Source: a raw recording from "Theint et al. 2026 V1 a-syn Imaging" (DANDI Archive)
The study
Thy1-jRGECO1a mice were injected in primary visual cortex (V1) with either alpha-synuclein pre-formed fibrils, which seed aggregates like those of Lewy body dementias, or a control solution, then imaged awake through a cranial window over the following months.

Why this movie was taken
It is one of many recordings of spontaneous or visually evoked activity, not chosen for what it shows. Mouse 408, awake and head-fixed, 5 months after injection (which injection is not stated), V1, 63 µm deep. Two-photon imaging of jRGECO1a, a red calcium indicator that brightens when neurons and their processes fire; it does not report aggregates. Left: fluorescence. Right: dF/F against each pixel's 30th percentile, 0% black to +67% white, smoothed; faint flickering grain is photon noise. By protocol, gratings in one of 8 directions lasted 1 s with 3 s of gray between; onsets and directions are not in the file. The clip is 59.6 s from a longer recording, 150 frames 0.4 s apart, each averaging 4 raw frames (10 Hz), so brief events are blurred. Pixels 1.1 µm. Sideways motion was aligned (shifts up to 8 raw pixels); motion in depth and bleaching were not corrected. Orientation may be rotated or mirrored.

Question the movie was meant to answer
What activity, if any, appears in this field during grating viewing, where, and when?

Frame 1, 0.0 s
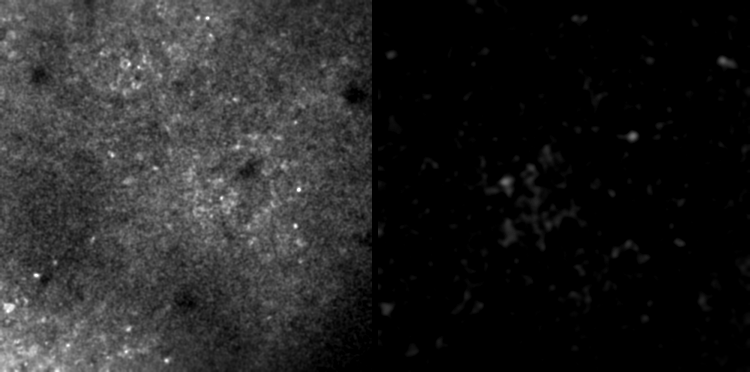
At a nominal 63 µm this plane already holds neuronal cell bodies: ring-shaped profiles with dark centres show in the upper-left cluster and around the central dark gap. The Thy1-jRGECO1a construct carries a nuclear export signal (PMC6181368), so each ring is cytoplasm around an unlabelled nucleus. The layer 1/2 border in mouse V1 typically lies near 120 µm (PMC7092962), so these are probably the most superficial layer 2 pyramidal cells, with layer 1 thinned under the window or the depth reading offset. The fine fluorescence between them is neuropil: dendrites, spines and axons. The smallest bright puncta are probably indicator stored in lysosomes, which is bright but responds little to calcium (PMC4846379), and the larger dark gaps are probably vessels.

When a pyramidal cell spikes, calcium enters and jRGECO1a brightens within tens of milliseconds; in V1 of anaesthetised Thy1-jRGECO1a mice it fell by half in 110–180 ms (PMC6181368). Gratings should recruit cells tuned to their direction and the neuropil around them, while arousal and running can change activity more broadly. The injected material is unknown, so the recording cannot tell us about alpha-synuclein effects.

The tissue is now mostly near baseline. A faint, patchy dF/F signal near the centre, with one brighter spot in it and another apart from it, suggests weak local calcium elevation. A single frame cannot say whether it is rising or decaying.

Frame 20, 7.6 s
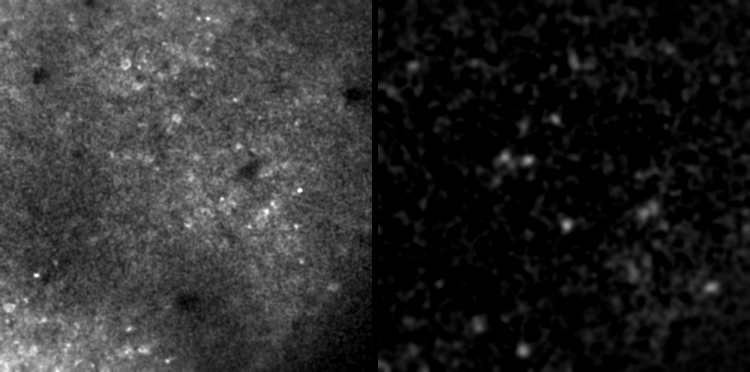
Small groups of cells fire briefly at changing places, and near 7 s the whole field responds as well. The central patch no longer stands out by 1.2 s. At 4.0 s three cell-sized profiles toward the lower right brighten in the same frame, and at 4.4 s a ring beside the dark gap at the right edge joins; all are gone by 5.2 s. That fits calcium entering on a spike or short burst and being cleared within about a second. The three lie roughly 50 µm apart, so they are probably separate neurons driven together rather than boutons on one axon.

At 6.8 to 7.2 s the neuropil rises by about a tenth over the whole field, most in the lower half, and is back by 7.6 to 8.0 s. A different set of cells fires with it, including one below-left of the central gap, one near the left edge and one at lower right. A shared volley of input to many dendrites and axons would produce both. Fine structure softens slightly at 7.2 s, so a small movement may add to the change. Without stimulus times, neither episode can yet be assigned to a grating.

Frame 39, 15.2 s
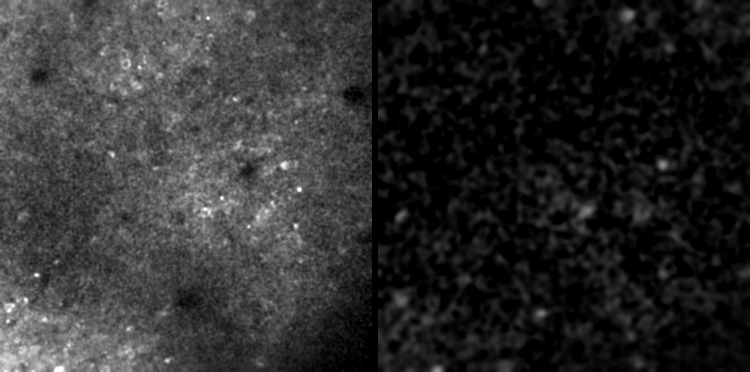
Neurons now fire in repeated volleys, the broadest so far at 12.0 to 12.4 s. After near silence at 8.4 s, when the neuropil lies below baseline, a ring-shaped cell right of the central gap and others fire at 9.2 to 9.6 s. At 11.2 s two cells beside the gap brighten together. Then at 12.0 s more than ten separated cells are active at once, including one near the left edge, one beside the right-edge gap, one at lower right and several around the central gap; a lower-edge cell joins at 12.4 s. Several are bright rings in raw fluorescence. Most are quiet by 12.8 s, as expected of short bursts in neurons sharing an input. A smaller set follows at 13.2 to 13.6 s, and the lower-edge cell fires again at 14.0 s.

The neuropil rises at 10.4 to 10.8 s and again at 14.0 s, after the rise near 7 s. That spacing of about 3.6 s is close to the 4 s grating cycle, so visual drive is plausible, though three rises are too few to establish it. The compact events are local calcium entry, because they brighten in raw fluorescence while their surroundings do not.

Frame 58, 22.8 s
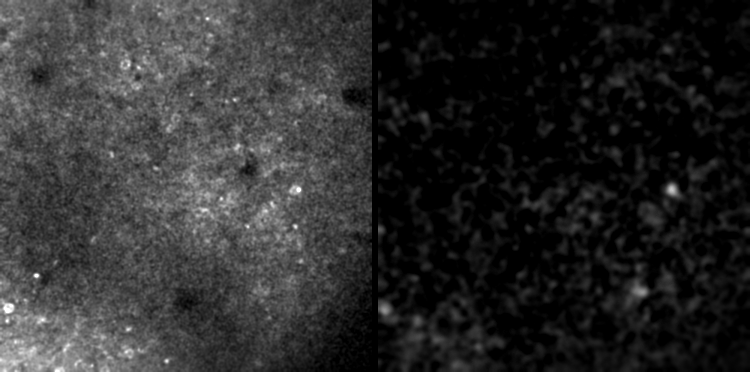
Neurons keep firing in brief, shifting groups, and some now fire again. At 16.4 s about a dozen cells are active, the clearest being three below and beside the central dark gap, the strongest also in raw fluorescence. The strongest lasts through 16.8 s, and all three are gone by 17.6 s. It fires again, more weakly, at 21.6 s without its two partners. Lying roughly 40 to 60 µm apart and each cell-sized, they are probably separate neurons that sometimes share input. The lower-left-edge cell fires from 18.8 to 19.6 s together with one just below the central gap, and one near the left edge fires at 19.2 s. At 22.8 s a cell just right of the gap, beside a persistent punctum, fires strongly.

That cell had already fired at 2.8 and 11.2 s, at spacings close to multiples of 4 s, and the left-edge cell at 7.2 and 19.2 s. This is what a neuron answering only some gratings in a 4 s cycle would do, though the number of repeats is small. The neuropil falls at 17.6 s and deeply at 20.4 s, with a strong rise between at 21.2 s that is off this beat, so ongoing or arousal-related activity probably contributes too.

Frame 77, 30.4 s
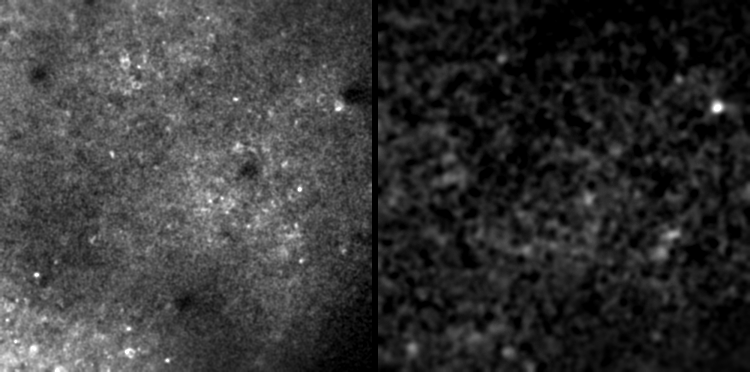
A second broad volley comes at 29.2 s, at least as wide as the one at 12.0 s: well over ten cells fire together across the field, several brightening in raw fluorescence too. Most go quiet by 30.4 s, as expected of brief spiking followed by calcium clearance. Because they are widely separated, probably many neurons shared an input.

Before this, firing was sparser: a cell just above the central dark gap and a distant one near the left edge at 24.0 s, one at the right edge and another at 25.2 s, and at 27.2 s the left-edge cell that had fired at 7.2 and 19.2 s, with a patch below-right of the gap. The left-edge cell's gaps of 12 and 8 s are whole multiples of the 4 s grating cycle. In the upper-left cluster a ring-shaped cell fires at 28.0 s, and at 29.2 s its touching, crescent-shaped neighbour joins it, so two adjacent neurons are active rather than one. Their dark centres are nuclei from which the indicator is excluded.

At 30.4 s a profile beside the dark gap near the right edge fires strongly, and one lower-right site from 29.2 s persists weakly. Diffuse neuropil is slightly raised over much of the field.

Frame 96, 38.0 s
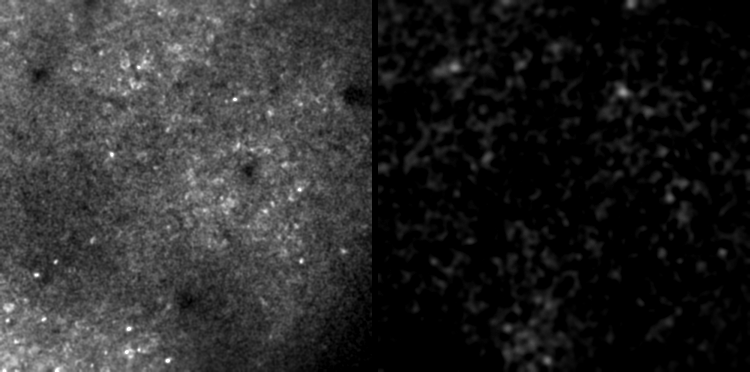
The field cycles from firing to near silence and back, and its brightness pattern begins a lasting change. The lower-left-edge cell and one just below the central gap fire from 30.8 to 31.6 s, the same pair that fired together near 19 s. At 32.0 s almost nothing is active and the neuropil is deeply depressed. At 34.4 s a single cell right of the upper-left cluster fires intensely in one frame. Firing then becomes scattered from 34.8 to 36.8 s: the left-edge cell again, cells at lower right and upper right, a patch below-right of the central gap, and the crescent-shaped cell of the upper-left cluster. By 38.0 s only weak sites remain.

The left-edge cell's peak at 35.2 s follows those at 7.2, 19.2 and 27.2 s by exact multiples of 4 s, and the neuropil peaks of 30.8 and 34.8 s are 4 s apart. This makes a response locked to the grating cycle likely.

From about 35 s, ring-shaped cells in the upper field begin to sharpen and individual puncta change brightness without reverting. Since puncta respond little to calcium, a small lasting change of depth is the likely cause, perhaps with some change in tonic activity.

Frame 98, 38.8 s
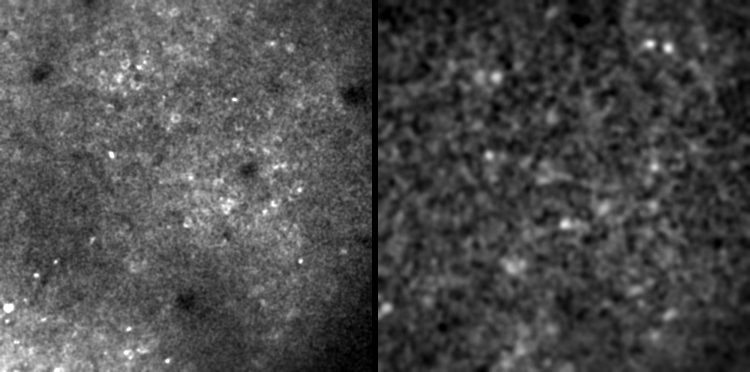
Over 0.8 s the field goes from near silence to scattered, co-occurring firing, with one set of cells handing over to another. At 38.4 s the crescent-shaped cell of the upper-left cluster and a ring beside the dark gap near the right edge, adjacent to the profile active at 30.4 s, brighten while a patch at the lower edge strengthens. By 38.8 s the first two no longer stand out. A neighbouring pair at upper right, other members of the upper-left cluster, a ring below-left of the central gap and the lower-left-edge cell now fire. Several brighten in raw fluorescence, supporting local calcium entry.

The neuropil rises in two steps to field-wide elevation, 4 s after its peak at 34.8 s, and the upper-right pair and the ring below-left of the gap have also fired before at spacings close to multiples of 4 s. Shared visual drive arriving with the grating cycle is therefore the likeliest source, with cells of similar preference recruited together. Newly sharp ring-shaped profiles belong to the slower change of plane under way since about 35 s, which raises the apparent baseline but would not make single cells switch within 0.4 s.

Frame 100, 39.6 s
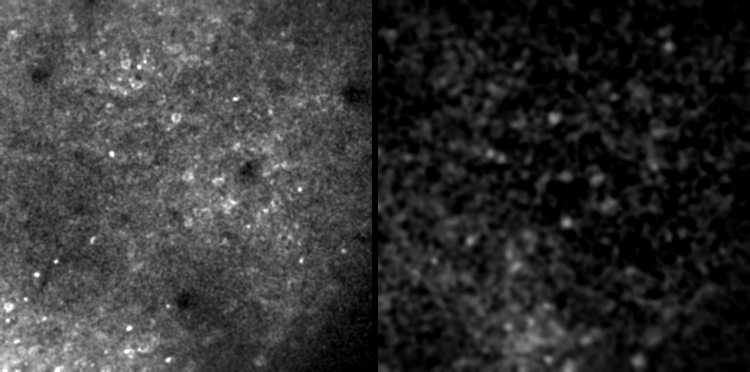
Individual cells finish short calcium transients while the neuropil elevation collapses. The ring-shaped cell below-left of the central gap, already active at 38.8 s, peaks at 39.2 s and is weaker but still visible at 39.6 s, as expected of a brief burst followed by clearance. One member of the upper-right pair persists faintly after its partner falls silent, so the two are separate units. Two cells near the left edge fire at 39.2 s and are gone 0.4 s later. The lower of them last fired at 35.2 s, 4 s earlier, adding to the evidence that some cells follow the grating cycle.

The neuropil drops over most of the field within 0.4 s. Calcium clearance can do this: the half-decay measured in V1 of Thy1-jRGECO1a mice is 110–180 ms (PMC6181368), so most of a signal can vanish between two frames once firing stops. No depth shift is needed. The lower-edge patch stays elevated through the fall, which could be sustained local activity, but this area has also been brightening with the slow change of plane.

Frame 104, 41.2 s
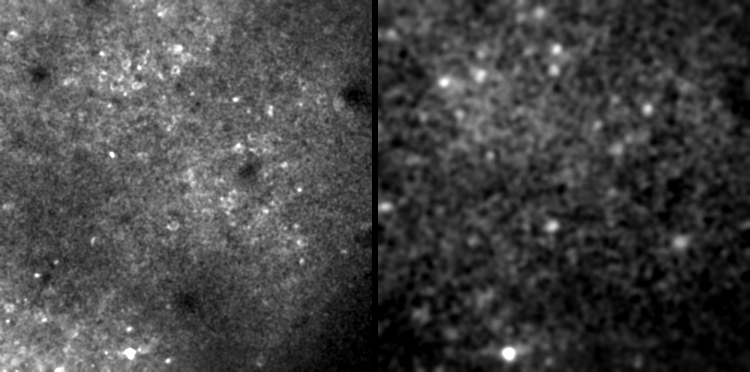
Firing moves from near silence to a widespread volley, comparable in extent to the one at 29.2 s. The last 39.6 s transients have largely ended by 40.0 s. A cell in the upper-left corner, which also fired at 39.2 s, rises at 40.4 s, peaks at 40.8 s and weakens, while a member of the upper-left cluster builds from 40.4 to 41.2 s, suggesting repeated spikes rather than one. By 41.2 s more than ten separated cells are active, including a ring below-left of the central gap. The strongest, at the lower edge, brightens intensely in raw fluorescence above dim neuropil, so it is probably firing a strong burst. Shared input probably recruited these neurons, with staggered onsets.

The lower-edge patch persists weakly at 40.0 s but falls below baseline by 40.4 s, so its activity was not long sustained. Neuropil is lowest at 40.0 s, when small puncta keep their contrast, so the low reflects less calcium rather than lost focus. It then recovers first around the upper-left cluster and only later in the lower field. Regional synaptic drive is the better explanation.

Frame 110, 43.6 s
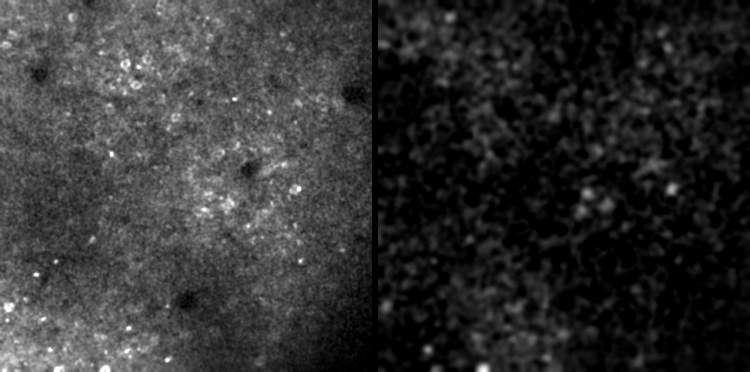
The volley peaks at 41.6 s, the widest activity yet, with more cells firing than at 41.2 s, including one just above the central dark gap and a close neighbour of the strong lower-edge cell. Most are quiet by 42.0 s, but two upper-left cells last until then, and the strong lower-edge cell fades through 42.4 s. Its longer transient suggests more spikes, while its neighbour's brief one marks a separate unit. Shared drive probably recruited these neurons, each responding for its own duration.

A second, sparser set then takes over. A ring-shaped cell right of the central gap and the lower-left-edge cell fire from 42.8 s, a cell near the upper-left corner at 43.2 s and one at the lower edge at 43.6 s. The first had fired at 2.8, 11.2 and 22.8 s, so it keeps returning at the same phase of a 4 s cycle. The first set came about 1.5 s earlier, so the two may answer different moments of the grating cycle, such as onset and offset.

By 43.6 s the neuropil has dropped over much of the field, ending this cycle. The weak trio below-left of the gap is close to noise and stays ambiguous.

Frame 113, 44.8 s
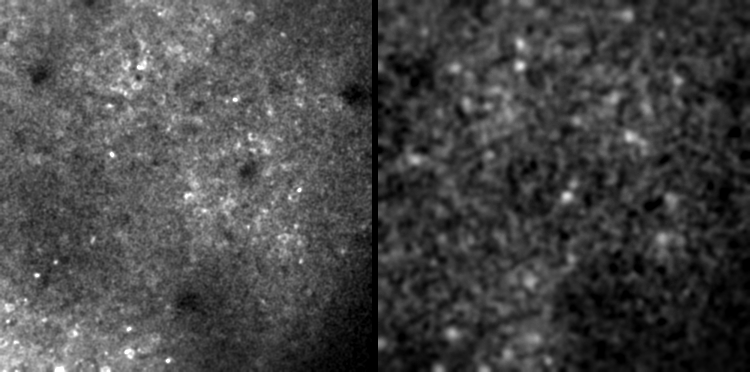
A new set of cells fires in the upper left while the lower field is at its low point, then activity becomes scattered as the neuropil rises. By 44.0 s the weak trio below-left of the central gap and the lower-edge cells are silent. Two separate cells, one left of the upper-left cluster and one near the left edge, fire strongly instead. Both brighten in raw fluorescence while most of the lower field lies below baseline, supporting local calcium entry. Both weaken over the next 0.8 s, as expected of short bursts followed by clearance.

A member of the upper-left cluster builds over 0.8 s, suggesting repeated spikes. A close pair of cells at lower right, one clearly a ring, fires at 44.4 s and fades into a diffuse patch. New cells above and below-left of the gap join at 44.8 s.

The neuropil low at 44.0 s is about a tenth below its recent level in the lower field but slight in the upper field. By 44.8 s it has risen everywhere, least in the lower-right corner. As at 40 to 41 s, the upper field recovers first, about one grating cycle later, so drive that reaches the upper field earlier fits better than an irregular depth shift.

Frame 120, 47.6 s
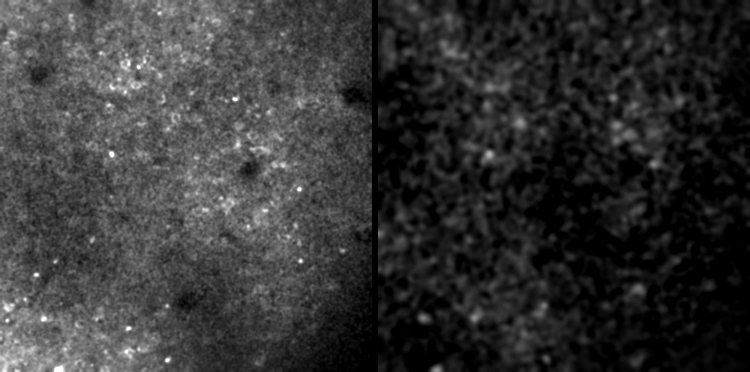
Local firing peaks and then gives way to near silence. At 45.2 s, 3.6 s after the 41.6 s volley, the neuropil is raised across the field, with a patch above the central dark gap, the lower-edge patch and many separate cells active together. By 45.6 s two cells dominate: a ring in the upper-left cluster and, strongest, one right of and below the gap. This ring builds from 45.2 s and brightens intensely in raw fluorescence, so it is a cell body probably firing a multi-spike burst. The upper-left cell is silent by 46.0 s and the other is only a trace there, gone by 46.4 s, a pace that rapid indicator decay explains without a depth shift.

Only isolated firing follows: the lower-left-edge cell at 46.8 s and the left-edge cell at 47.2 s. The latter fired at 35.2 and 39.2 s, so it has again waited a whole number of 4 s cycles.

At 47.6 s the neuropil has sunk by similar amounts in upper and lower field. It looks lowest below and right of the gap mainly because the upper field has become lastingly brighter. Some remaining spots coincide with persistent puncta that gained brightness in the slow change of plane, so they need not be firing.

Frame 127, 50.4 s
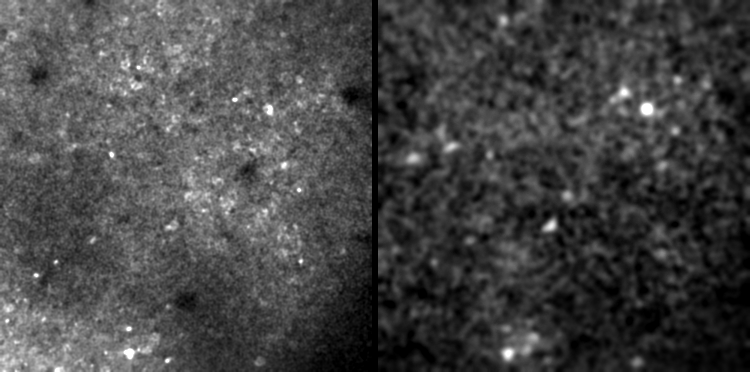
Local firing stays nearly silent for about two seconds, then restarts at one cell and spreads to several others. At 48.0 s the neuropil falls by a similar amount over the whole field while ring-shaped profiles and puncta stay sharp, so the fall is lost activity rather than lost focus; it comes 4 s after the low at 44.0 s and 8 s after that at 40.0 s. A persistent punctum left of the centre looks raised through this fall only because it became lastingly brighter at about 35 to 40 s. Partial recovery follows, with only weak local signals, including a lower-edge cell at 48.4 s.

At 50.0 s a compact cell above and right of the central gap fires strongly, before the neuropil rises much. It is stronger still at 50.4 s and intense in raw fluorescence, so continued spiking is likely. A close neighbour, two cells near the left edge and one below-left of the gap then join, while the lower-edge cell and its adjoining patch strengthen again. Shared input probably recruited these neurons with staggered onsets as the neuropil rose.

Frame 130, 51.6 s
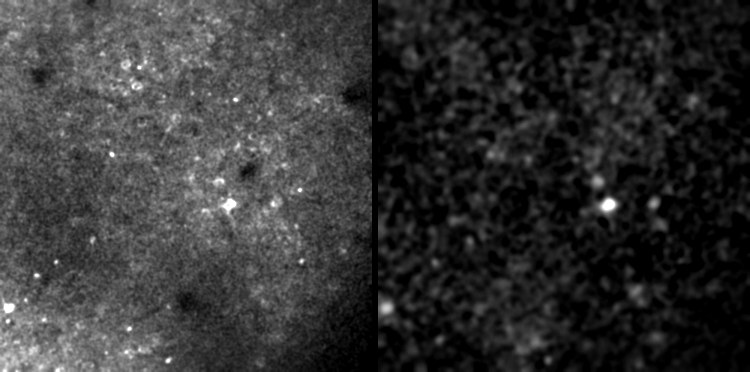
Firing shifts from the scattered group to two cells with unusually sustained activity. By 50.8 s the strong cell above and right of the central gap has lost more than half its signal and its neighbour is silent, a pace that rapid indicator decay allows. In the same frame a cell just below the central gap and the lower-left-edge cell light up together.

Both stay active to 51.6 s, far outlasting most events here, so continued spiking is more likely than one brief burst. The first is intense in raw fluorescence, with short extensions that are probably the base of its dendrites. Its activity persists while the surrounding neuropil falls at 51.6 s, favouring real calcium entry. These two cells also fired together near 19 s and 31 s. The gaps of about 12 and 20 s are multiples of the 4 s grating cycle, so they probably share a visual preference, perhaps the same direction, although the directions are not recorded.

Two upper sites fire only at 51.2 s. By 51.6 s a ring-shaped neighbour above the strong cell and another to its right are weakly raised, probably late recruits.

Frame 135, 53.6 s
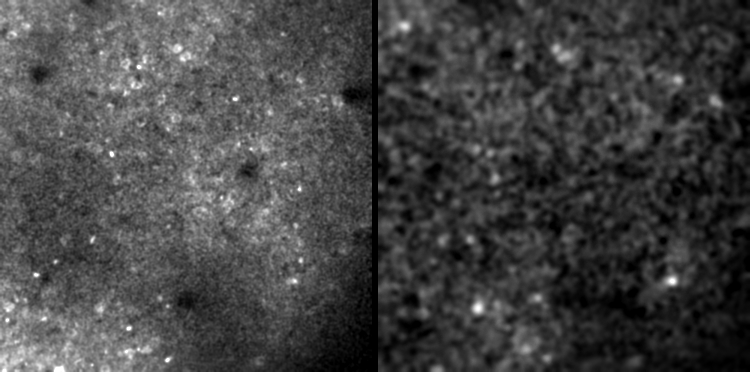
The sustained bursts end and firing restarts in the upper field, then spreads to scattered cells. By 52.0 s the strong cell just below the central gap leaves only a trace and the lower-left-edge cell no longer stands out. Neuropil sinks over the whole field at once, 4 s after its low at 48.0 s, while puncta keep their contrast. That fits the end of a grating-cycle response, with calcium cleared between frames.

At 52.4 s a cell in the upper-left corner fires intensely, also in raw fluorescence, while the lower neuropil is still depressed. This favours local calcium entry. It stays strong at 52.8 s, weakens, and is replaced by a close neighbour at 53.6 s, so the two are probably separate neurons. A cell right of the upper-left cluster, active since 52.4 s, also gains a neighbour. By 53.6 s distinct lower-left and lower-right cells fire, suggesting shared but staggered recruitment.

Neuropil recovers from the upper field downward over about 1.6 s. This repeats the order seen after the lows at 40 and 44 s, at the same point of the 4 s cycle, which favours regional synaptic drive over a chance tilt of the plane.

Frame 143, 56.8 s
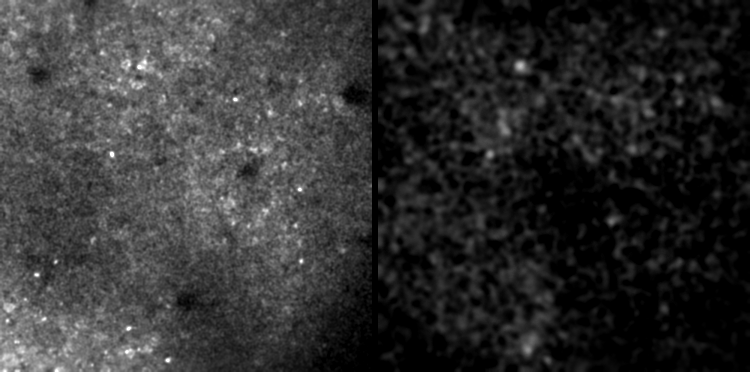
Scattered firing gives way to three separate calcium transients, then a different set of cells takes over. The 53.6 s cells are mostly silent by 54.0 s, and a pair at upper right fires at 54.4 s. By 54.8 s two ring-shaped cells, right of and below-right of the central gap, fire intensely, with a weaker third at lower right. The below-right cell fades fastest; the other two decay through 55.6 s. These staggered declines fit clearance after different spike numbers. The cell right of the gap has now fired at about 2.8, 11, 23, 43 and 55 s, always within about half a second of the same phase of a 4 s cycle. It is the clearest case of a neuron that answers some gratings and not others.

At 56.0 s a member of the upper-left cluster fires strongly among many weaker sites, and at 56.4 s the ring beside the right-edge gap joins, as it did at 12.0 to 12.4 and 38.4 s. By 56.8 s only the cluster cell still stands out. The neuropil has by then fallen about equally everywhere. It looks lowest right of and below the centre because the upper field has become lastingly brighter.

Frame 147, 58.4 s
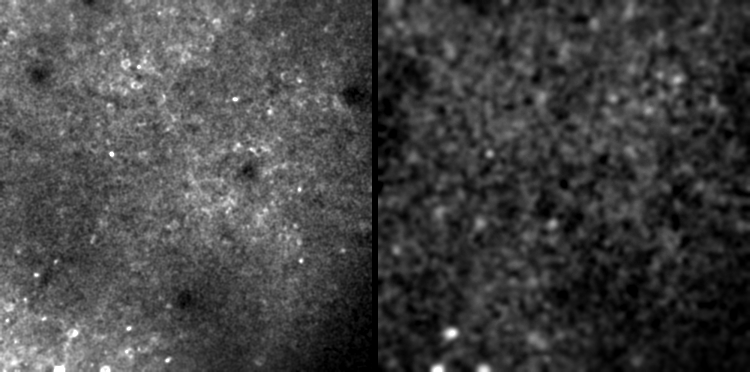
Firing restarts at scattered cells as the neuropil recovers, ending in a strong, nearly synchronous trio along the lower edge. The upper-left cluster cell fades by 57.2 s. A cell in the upper right and another near the left edge fire at 57.6 s; the first weakens by 58.0 s and the second no longer stands out, consistent with brief bursts and calcium clearance.

One lower-edge cell, separate from the lower-left-edge cell of earlier moments, is weakly raised from 57.2 s, then fires intensely at 58.4 s with two neighbours that appear abruptly. All three are bright in raw fluorescence while nearby neuropil rises little, favouring local calcium entry. Two of them also fired close together at 45.2 s without the third being strong, so they are probably separate neurons sharing an input rather than parts of one cell.

Neuropil again recovers slightly earlier in the upper than in the lower field, as after the lows at 40, 44 and 52 s. Fine structure stays steady through the rise, so regional synaptic drive, repeating with the 4 s cycle, is the better explanation than a depth shift.

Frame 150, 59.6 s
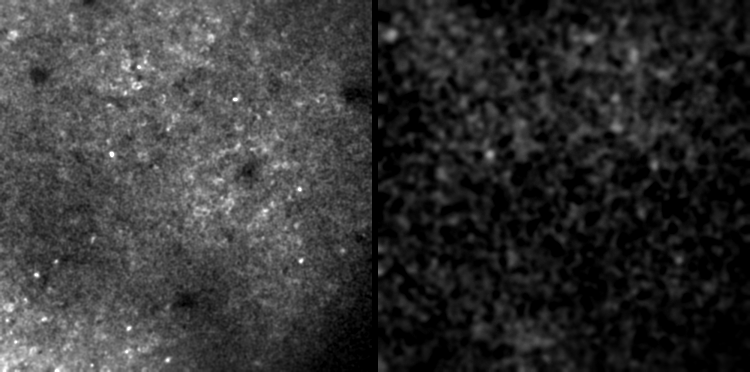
Local firing passes quickly from the lower-edge trio to new, separate cells, then nearly stops. By 58.8 s the trio has weakened and one cell at lower right fires while the neuropil rises. At 59.2 s a cell near the upper edge fires intensely, also in raw fluorescence, with weaker ones in the upper-left corner, at the left edge and near the lower dark gap. The lower-right and left-edge cells are again on their usual phase of the 4 s cycle. Only the upper-left-corner cell clearly remains at 59.6 s, perhaps after more spikes.

Neuropil then falls over the whole field, ending another cycle. The persistent punctum left of centre and the upper field look raised because they became lastingly brighter after about 35 to 40 s.

Across this minute the neuropil follows a 4 s cycle, lowest about every 4 s and highest about 3 s after each low, and many cells fire at fixed phases of it. One group fires about 1.6 s after another, and each cell takes part in only some cycles. That is strong evidence for responses timed by the gratings, since the same mouse showed no such rhythm in front of a black screen. Onset times are missing, so which phase follows grating onset, and each cell's preferred direction, stay unknown.

